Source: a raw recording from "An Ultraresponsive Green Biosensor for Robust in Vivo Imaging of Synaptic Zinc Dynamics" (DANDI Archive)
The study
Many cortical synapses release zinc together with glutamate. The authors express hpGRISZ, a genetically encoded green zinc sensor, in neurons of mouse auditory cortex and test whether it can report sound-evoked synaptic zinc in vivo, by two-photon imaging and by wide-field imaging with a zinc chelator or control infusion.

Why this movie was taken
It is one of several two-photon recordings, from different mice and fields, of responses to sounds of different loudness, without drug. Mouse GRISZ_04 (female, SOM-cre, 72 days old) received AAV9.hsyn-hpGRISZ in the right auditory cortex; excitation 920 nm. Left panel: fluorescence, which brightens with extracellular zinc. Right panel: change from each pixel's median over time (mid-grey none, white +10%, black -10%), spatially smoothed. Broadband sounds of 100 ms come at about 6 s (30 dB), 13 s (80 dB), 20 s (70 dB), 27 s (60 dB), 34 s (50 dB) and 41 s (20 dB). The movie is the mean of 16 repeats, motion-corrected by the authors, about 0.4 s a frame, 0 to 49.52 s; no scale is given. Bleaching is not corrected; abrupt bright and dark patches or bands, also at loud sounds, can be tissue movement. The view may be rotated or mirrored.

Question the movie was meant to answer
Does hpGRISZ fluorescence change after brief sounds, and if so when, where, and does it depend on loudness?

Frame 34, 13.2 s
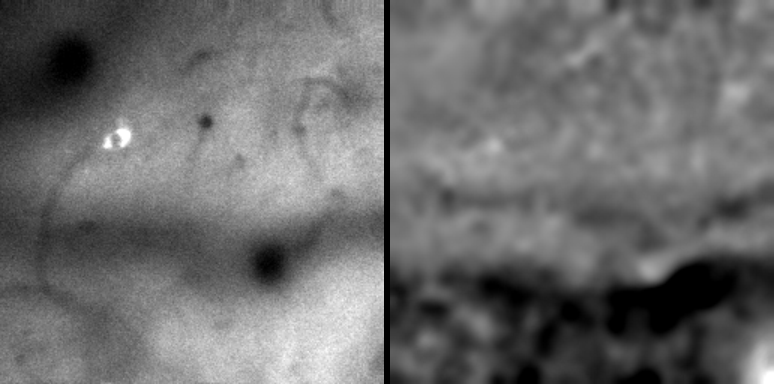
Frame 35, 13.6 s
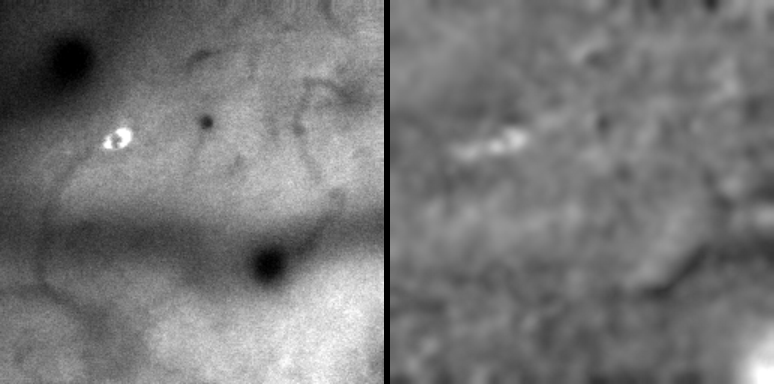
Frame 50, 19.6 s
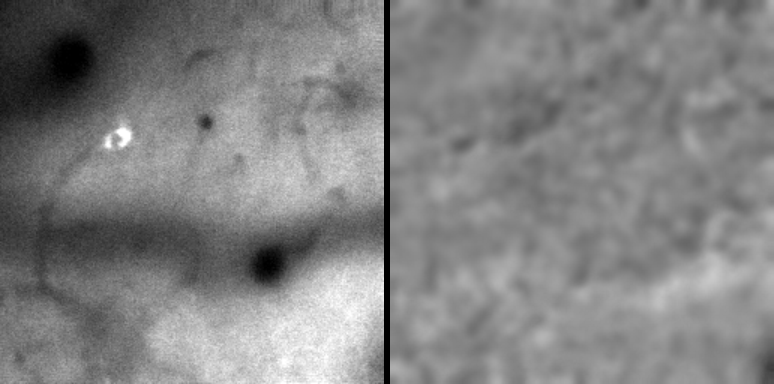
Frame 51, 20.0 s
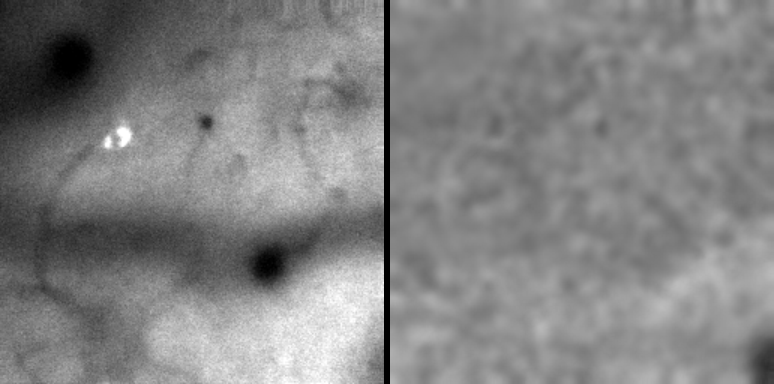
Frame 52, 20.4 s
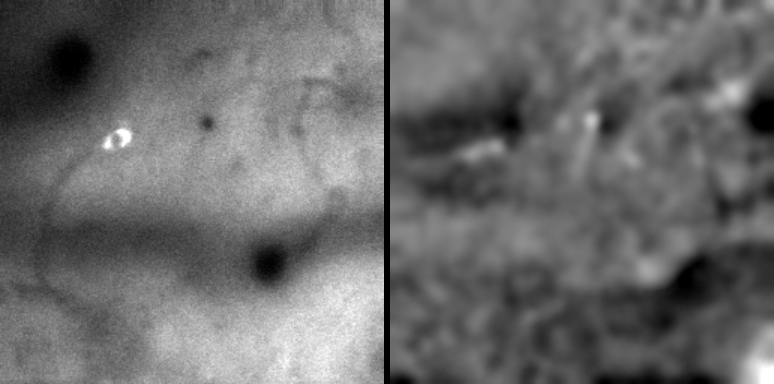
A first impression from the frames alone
Loud sounds jolt the cortex in a loudness-ordered way and dim the sensor instead of brightening it. Frames: the tissue dims abruptly, with paired light-dark changes at separate vessels, at 13.2 s (80 dB), 20.4 s (70 dB) and 27.2-27.6 s (60 dB), and weakly at 34.3 s (50 dB). The earlier notes measured mean frame-to-frame changes of about 5, 3.6, 1.9 and 1.3%, against 0.8% in silence. Known: sounds evoke body movements in head-fixed mice. Inference: movement itself carries a loudness curve, so it could mask a zinc rise of a percent or so, or imitate a loudness-dependent response in a region with the other sign, such as the far corner. Level and order are confounded for the loud sounds, so habituation is an alternative.

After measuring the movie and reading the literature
Loud sounds shake the imaged brain, disturbing sensor signal
In five recordings from four mice the loudest sounds abruptly disturb the two-photon picture, most likely because the animal twitches, and in three of the five the zinc-sensor image dims overall, which could hide a small real zinc rise.

Sounds loud enough to startle can move the brain beneath the objective. No video, zinc-blind fluorophore, single repeat or z stack is available, so the cause here is inferred; what is seen is a sound-locked, level-dependent disturbance.

In the main movie frame-to-frame change reaches 6.3, 4.4, 2.5 and 2.0% at 80, 70, 60 and 50 dB against 1.4% in silence. Across the four fields with known levels, 12 of 16 sounds of 50 dB and above exceed every silent window, against 0 of 8 at 20 and 30 dB; the 80 dB (or 13 s) sound does so in 5 of 5 fields from four mice. Net dimming is narrower: 3 of 5 fields, two mice. Strict loudness order holds in 2 of 4 fields.

Movement is the best reading. Residual displacement accompanies loud sounds, horizontal bands cut across anatomy as if tissue moved during a raster frame, a far corner brightens by 10-14% while its neighbour dims, and the main movie's loud responses reproduce its spontaneous pattern beyond the quiet null.

Several results go against a simple version. A rigid lateral shift explains only 14% of the 80 dB change, and a uniform gain helps much more; 44 of 46 blocks dim together. Axial motion would do this, but it was not measured, and absorption by blood could contribute, especially to the slow recovery. The pattern match fails in mouse 02 and is mostly within the null in 05A. Brightness follows residual position in one field only. At 20 dB the main field shifts more than at 50 dB, in the opposite direction.

Level and order are partly separated. The first, 30 dB sound evokes nothing in 4 of 4 fields, and a late 40 dB sound evokes a jolt in 2 of 2 fields of one mouse. Simple decline with order fails, yet that 40 dB sound rivals 50 or 60 dB, so short-term adaptation probably contributes.

The masking claim remains untested. Wide-field imaging of the sensor in another mouse brightens by roughly 0.6% on regional average, more briefly after chelation, though a transient of about 0.4% remains. Two-photon residuals show no consistent rise, but my test would lose most of a 1.5% rise. Imitation of a rise has support in one field, 10 of 48 blocks.

The nearest paper opened shows mice whisking and twitching to tones from about 50 dB and almost always at 80 dB; axial artefacts and false sensor dimming are also known. New here is only the instance in zinc-sensor loudness recordings. The source paper was unreadable, so its handling of movement is unknown.

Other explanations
1. True zinc fall or sensor quenching, about 5%. For: in main 44 of 46 blocks dim together and a uniform gain improves the fit. Against: opposite corner; 80 dB raises 12 of 48 blocks in 02 and 10 of 48 in 05B; wide-field brightens.
2. Haemodynamic absorption: about 10% as main cause of the abrupt change, about 30% as contributor to the slow recovery. For: GFP dims about 1 s after whisker stimulation (PMC10853926); 05A at 50 dB deepens to -8% about 1.5 s after onset; the uniform component. Against: full size within 0.4 s at 70-80 dB and raster bands. No vessel-diameter test was run.
3. Pure decline with order, about 3%: first 30 dB sound gives nothing, 0 of 4 fields. Adaptation as a contributor is likely, not tested with random order.
4. Direct acoustic vibration of microscope or preparation, about 5%: untested; does not by itself explain the lasting step.
5. Registration, averaging or frame-pairing, about 5% as sole cause, likely contributor in single frames (see tried_and_rejected).
6. Hidden zinc rise: neither shown nor excluded. Residuals are -0.75 to +0.33% without level order; an injected +1.5% returns only about 0.15-0.5%.

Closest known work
Nearest: PMC13326863 (opened): tones trigger whisking with whole-body twitches, significant at 50 dB SPL and possibly below, on almost every trial at 80 dB, no session-long habituation but smaller after a preceding loud tone, onset 67-100 ms. Same: level range, speed, short-term history. Differs: whisker video and calcium imaging; in the passages read, no brain displacement or zinc sensor. Left as new: only the instance, i.e. level-dependent image disturbance in these zinc-sensor recordings.
PMC9905016 (opened): sounds evoke stereotyped, loudness-influenced movements that predict visual-cortex activity; neural, not optical.
PMC7318612 (opened): running shifts cortex axially, commonly up to 5 um, and changes apparent correlations; same mechanism, other trigger.
PMC10853926 (opened): whisker stimulation dims a serotonin sensor and GFP alike; a second fluorophore reveals the true rise; attributed to haemodynamics. Same masking logic.
PMC5876454 (opened): zinc in auditory cortex; body tube and sedative used to reduce movement; background.
PMC13251989 (search result only): arousal versus sensory acetylcholine.

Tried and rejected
- Lateral shift as sufficient cause: rejected, 14% of the 80 dB change in main.
- Brightness-position correlation as a general rule: holds in 1 of 5 fields.
- Pattern match as a general rule: 02 fails, 05A mostly within its quiet null.
- The near-horizontal edge at 80 dB in main lies close to the vessel border, so alone it is ambiguous; a check gives the cleaner evidence.
- Strict loudness order: 2 of 4 fields.
- Bleaching: abrupt step, not gradual. Saturation: 0.07% of pixels.
- Raw-data processing: the display's dF panel was not used for two-photon measurements. Averaging 10 or 16 repeats cannot create a sound-locked change from unlocked motion, but a few large trials could dominate, and single repeats are unavailable. Pairing of frames and residual registration can produce single-frame bands; they do not readily explain recovery over 1-4 s or the level trend. The tissue step at 80 dB may be partly registration.
- Zinc rise after pattern subtraction: insensitive test.
- A check wide-field numbers discarded (wrong array axis); a check pattern null had 0-1 windows, replaced by a check.

